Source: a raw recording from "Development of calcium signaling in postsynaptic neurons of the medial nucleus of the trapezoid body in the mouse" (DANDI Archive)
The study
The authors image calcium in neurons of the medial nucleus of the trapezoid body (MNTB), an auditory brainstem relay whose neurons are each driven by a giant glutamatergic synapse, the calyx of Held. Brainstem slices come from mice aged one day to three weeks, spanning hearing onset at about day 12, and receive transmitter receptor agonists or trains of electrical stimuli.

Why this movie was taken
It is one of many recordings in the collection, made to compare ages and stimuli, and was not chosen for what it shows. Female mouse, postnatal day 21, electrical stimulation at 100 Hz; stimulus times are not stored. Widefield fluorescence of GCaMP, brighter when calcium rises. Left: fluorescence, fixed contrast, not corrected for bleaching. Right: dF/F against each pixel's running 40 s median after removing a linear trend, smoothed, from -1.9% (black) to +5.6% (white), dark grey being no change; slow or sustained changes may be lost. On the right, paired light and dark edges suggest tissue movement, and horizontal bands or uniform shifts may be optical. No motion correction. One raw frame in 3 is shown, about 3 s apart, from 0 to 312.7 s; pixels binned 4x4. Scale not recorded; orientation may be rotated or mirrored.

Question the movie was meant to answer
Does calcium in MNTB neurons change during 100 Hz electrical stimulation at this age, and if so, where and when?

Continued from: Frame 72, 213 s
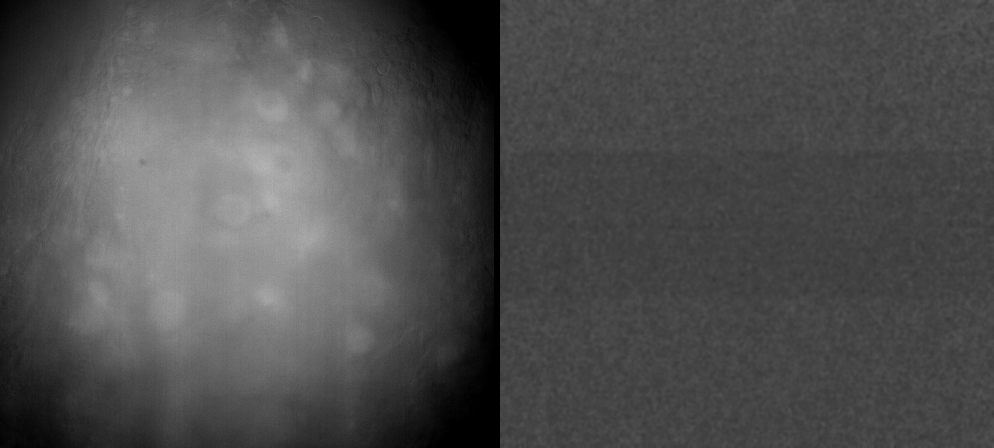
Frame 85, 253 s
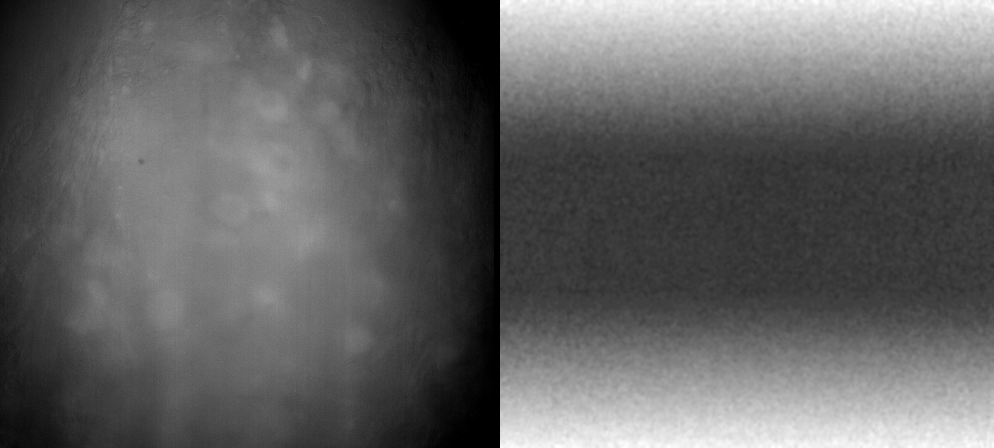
The MNTB neurons show no convincing calcium response between 213 and 253 s, but the slice moves again. Faint relief appears in the axon bundles at 226 s and strengthens by 235 s. By 241 s the tissue has slipped by about 5 to 8% of a soma diameter, outlining fibres and somata across the nucleus over a diffuse brightening of about 0.5 to 0.9%. One lower flank soma turns dark at 235 s, but its neighbours do not fill with signal; displacement explains this better than calcium clearance.

The relief fades by 253 s. The upper somata have moved most of the way back, but the central and opposite-flank tissue remains displaced, so the slice has deformed unevenly and the running baseline has absorbed its new position.

Cells and haze then dim together, to about 0.7% below their earlier trend by 250 s, and the somata lose contrast over the haze slightly faster than before, without clear blurring. A small change of depth or illumination would explain this. At 247 s the middle almost equals its own median, so its flatness is not evidence of silence, but no soma gains on its haze either. Outer banding limits judgement at 253 s. This is a second candidate stimulus time, weaker and slower than that at 75 s; bath disturbance remains equally plausible.

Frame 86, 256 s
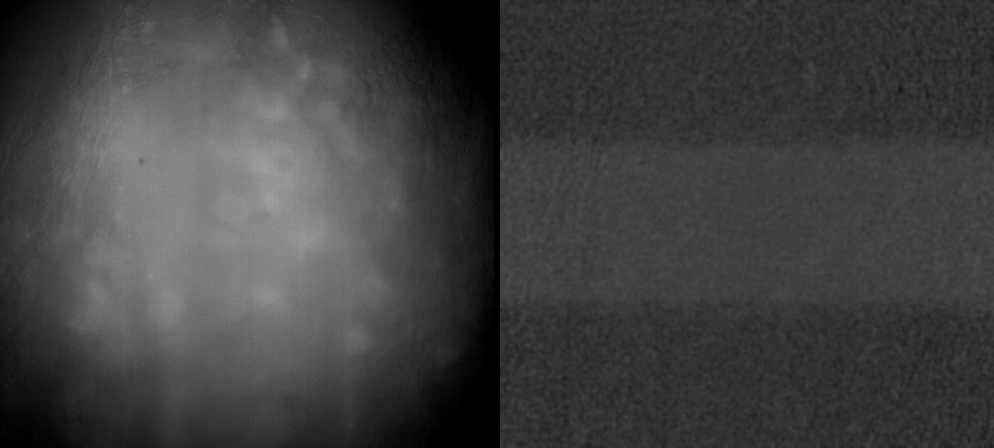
The MNTB neurons still show no convincing calcium response at 256 s, and the outer cells can be judged again. The roughly 5% brightening over them has gone within 3 s, leaving somata, neuropil and fibre bundles there about 0.4% below zero, while the middle returns from slightly below zero to about zero. No filled cell body remains in either region, so a large, lasting load hidden at 253 s is unlikely, though a small or brief one could have been missed.

One small, elongated bright structure in the upper group gains a very faint streak. It is near the noise and appears alongside fine relief in the flanking axon bundles, so slight movement explains it better than calcium entry. The tissue is indeed still creeping back from the 241 s slip, which had not ended when the relief faded at 253 s.

The somata stand out less from the haze than early in the recording, but their outlines remain recognizable, so cell-shaped signals can still be judged. This frame does not show whether the 241 s disturbance marked the train.

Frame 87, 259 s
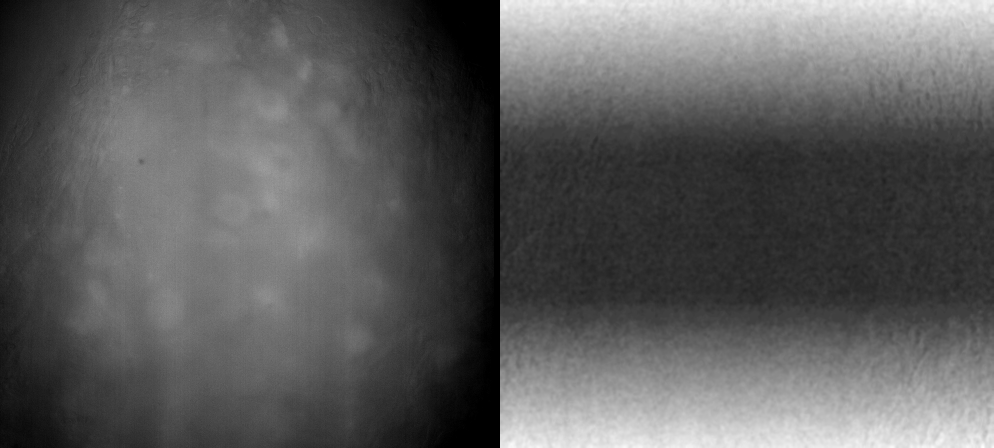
The MNTB neurons still show no calcium response at 259 s. Somata, neuropil and fibre bundles in the middle of the nucleus fall together by about 0.6%, while tissue toward the upper and lower edges rises together by up to about 5%. This is the same optical pattern as at 141 s, and it returns only 6 s after the brightening at 253 s.

The central neurons remain the useful test. One of them shows a brighter rim around a dimmer centre in the raw fluorescence, probably GCaMP-filled cytoplasm around the nucleus, so calcium entry should light up a ring or soma there. Neither it nor its neighbours separates from the neuropil, so any load is below detection, although their reduced contrast over the haze lowers sensitivity. A rise of a few percent in the outer somata could be hidden.

Fine relief persists in the axon bundles of both flanks, consistent with slight residual movement. The train's timing remains unknown.

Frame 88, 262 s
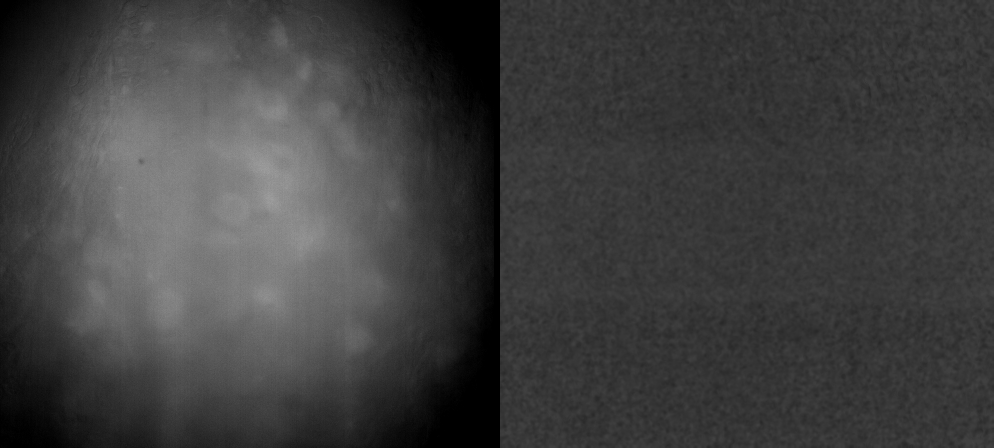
The MNTB neurons still show no calcium response at 262 s, and the outer cells can be judged again. The brightening of up to about 5% over them has gone within 3 s, leaving somata, neuropil and fibre bundles there a few tenths of a percent below zero, while the middle of the nucleus recovers from its 0.6% deficit to about 0.2% below zero. Because both regions reverse together without following any cell outline, illumination or exposure explains this better than neurons clearing calcium.

No filled soma or cytoplasmic ring remains, including at the central cell with the dimmer centre. A large, lasting load hidden in the outer neurons at 259 s is therefore unlikely, though a small or brief one could have been missed, especially with the somata now standing out less from the haze. Relief in the axon bundles is now faint and mostly confined to the upper part of one flank, so movement is probably slight. Whether the train has run remains unknown.

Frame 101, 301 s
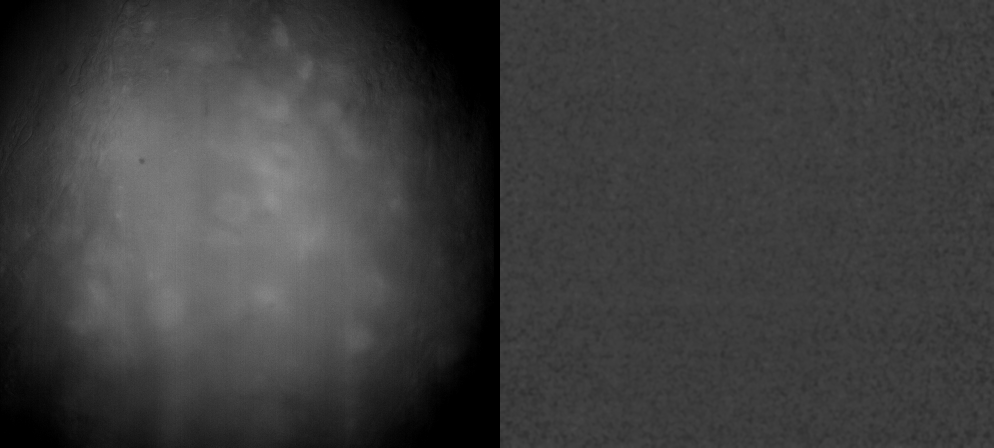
The MNTB neurons still show no detectable calcium response between 262 and 301 s. Somata, neuropil and fibre bundles lie evenly about 0.1% above zero at 283 s and close to zero at 295 and 301 s, with no filled soma or cytoplasmic ring, including at the central cell with the dimmer centre. Outer brightening of about 1.3% at 277 s and 0.5% at 289 s crosses cells and fibres alike and is gone in the next frames, so it remains optical.

A sustained load could be absorbed by the running median, but in the raw fluorescence no soma gains on its surrounding haze; all dim together, and the somata dim faster than the haze. Bleaching or cells leaving the focal plane could do this, whereas calcium loading would do the reverse. Their outlines are no more blurred than after the 241 s disturbance, but their lower contrast limits sensitivity. Faint relief in the axon bundles of one upper flank fits the slow drift, which has resumed there. Strong clearance, unrecruited axons or an absent train still cannot be separated.

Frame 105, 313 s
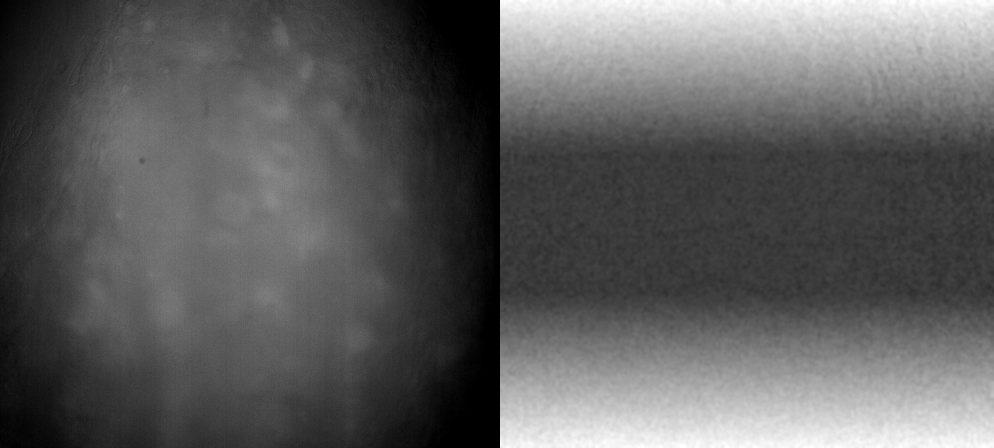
The MNTB neurons end the recording with no detectable calcium response. Cells, neuropil and fibre bundles dip together by about 0.4% at 304 s and are back near zero by 307 to 310 s, with no filled soma or cytoplasmic ring. At 313 s the outer tissue brightens by up to about 5% in the familiar optical bands, which could hide a small rise there. The middle stays near zero although its raw fluorescence looks dimmer, so its flatness alone is weak evidence; however, no central soma gains on its haze either. Relief strengthening in one upper flank's axon bundles fits continuing slow drift.

Over the whole movie, no soma shows a convincing response. The largest change was the uniform 3 to 4% step at 75 s, with a slip of the slice; it and the slower slip around 241 s remain possible but unproven stimulus times. Strong buffering and clearance at P21 could keep 100 Hz loads below detection, but unrecruited axons, brief missed transients and dilution of each soma's signal by haze remain alternatives.

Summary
MNTB principal neurons each receive a calyx of Held, whose glutamate drives precisely timed spikes. Calcium can enter with those spikes and through glutamate receptors, and buffers and pumps then limit and clear it. In this P21 slice, about a dozen GCaMP-bearing somata were visible against haze and flanking fibre bundles. No soma showed a convincing calcium rise between 0 and 313 s. The largest event was an abrupt rise of 3 to 4% in raw fluorescence between 72 and 75 s. It was nearly equal in somata, haze, fibres and dim margins and decayed only slowly, so a change in illumination or exposure is more likely than calcium. Outer brightening of up to about 5%, as at 141, 253 and 313 s, crossed cells and fibres alike and was almost certainly optical.

The slice drifted slowly and slipped by about 5 to 8% of a soma diameter at 72 to 81 s and again at 226 to 241 s. The first slip reversed by about 90 s; after the second the upper somata mostly returned while the rest stayed displaced. Cells and haze dimmed throughout, probably from bleaching or weaker illumination, partly in small steps (126, 141 s).

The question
The movie answers the question only partly. I saw no somatic calcium change anywhere, so I can give no place or time for a response. The best evidence is that each soma's fluorescence relative to its surrounding haze stays steady to within about 0.1% in typical frames, including the flat ones at 48 to 54, 138, 162, 168, 180 and 295 to 301 s. Since a soma's light above the haze is only 1 to 4% of the total, a rise of roughly a tenth to a fifth of that light should have shown in most cells. A brief transient between displayed frames, a smaller load, or one shared equally by cells and haze could be missed. In a P7 recording from the same collection, also at 100 Hz, the tissue brightened by about 3 to 10%, very unevenly, and fell back within roughly 10 s. Nothing here resembles that. The 75 s step is a candidate stimulus time and the 241 s slip a weaker one; both are unproven. Without stimulus times or evidence that axons were recruited, small loads in well-buffered neurons cannot be separated from failed stimulation.

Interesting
1. The somata differ in GCaMP distribution: an upper and a central soma have dim centres, while others, including the brightest, look evenly filled. In neonatal cortical slices, GCaMP-filled neurons are associated with slicing injury and do not join stimulus-evoked activity (PMC11232372). Filled cells here could likewise be damaged, but focus depth could mimic filling. Confidence is low; confocal stacks with a nuclear dye and viability marker would test it.

2. At 72 to 75 s fluorescence stepped up everywhere by 3 to 4% just as the slice slipped. Stimulation can swell cells and change slice optics (PMC3585794), and diffuse neuropil calcium could add a little, but the uniformity and persistence favour a lamp, exposure or bath disturbance. I am confident of the step and the movement, not of their cause. Logged stimuli, a calcium-insensitive reference channel, and tetrodotoxin or glutamate blockers would separate these.

3. The somata lose contrast over the haze at very different rates. From about 66 to 306 s the initially brightest soma loses about 60% and one low flank soma about 55%, while two lower somata lose under 20%. Uneven drift in depth, faster bleaching, or indicator leaking from damaged cells could each explain this; falling calcium is less likely. Confidence is high for the difference, low for the cause. Repeated z-stacks with a volume dye would test it.

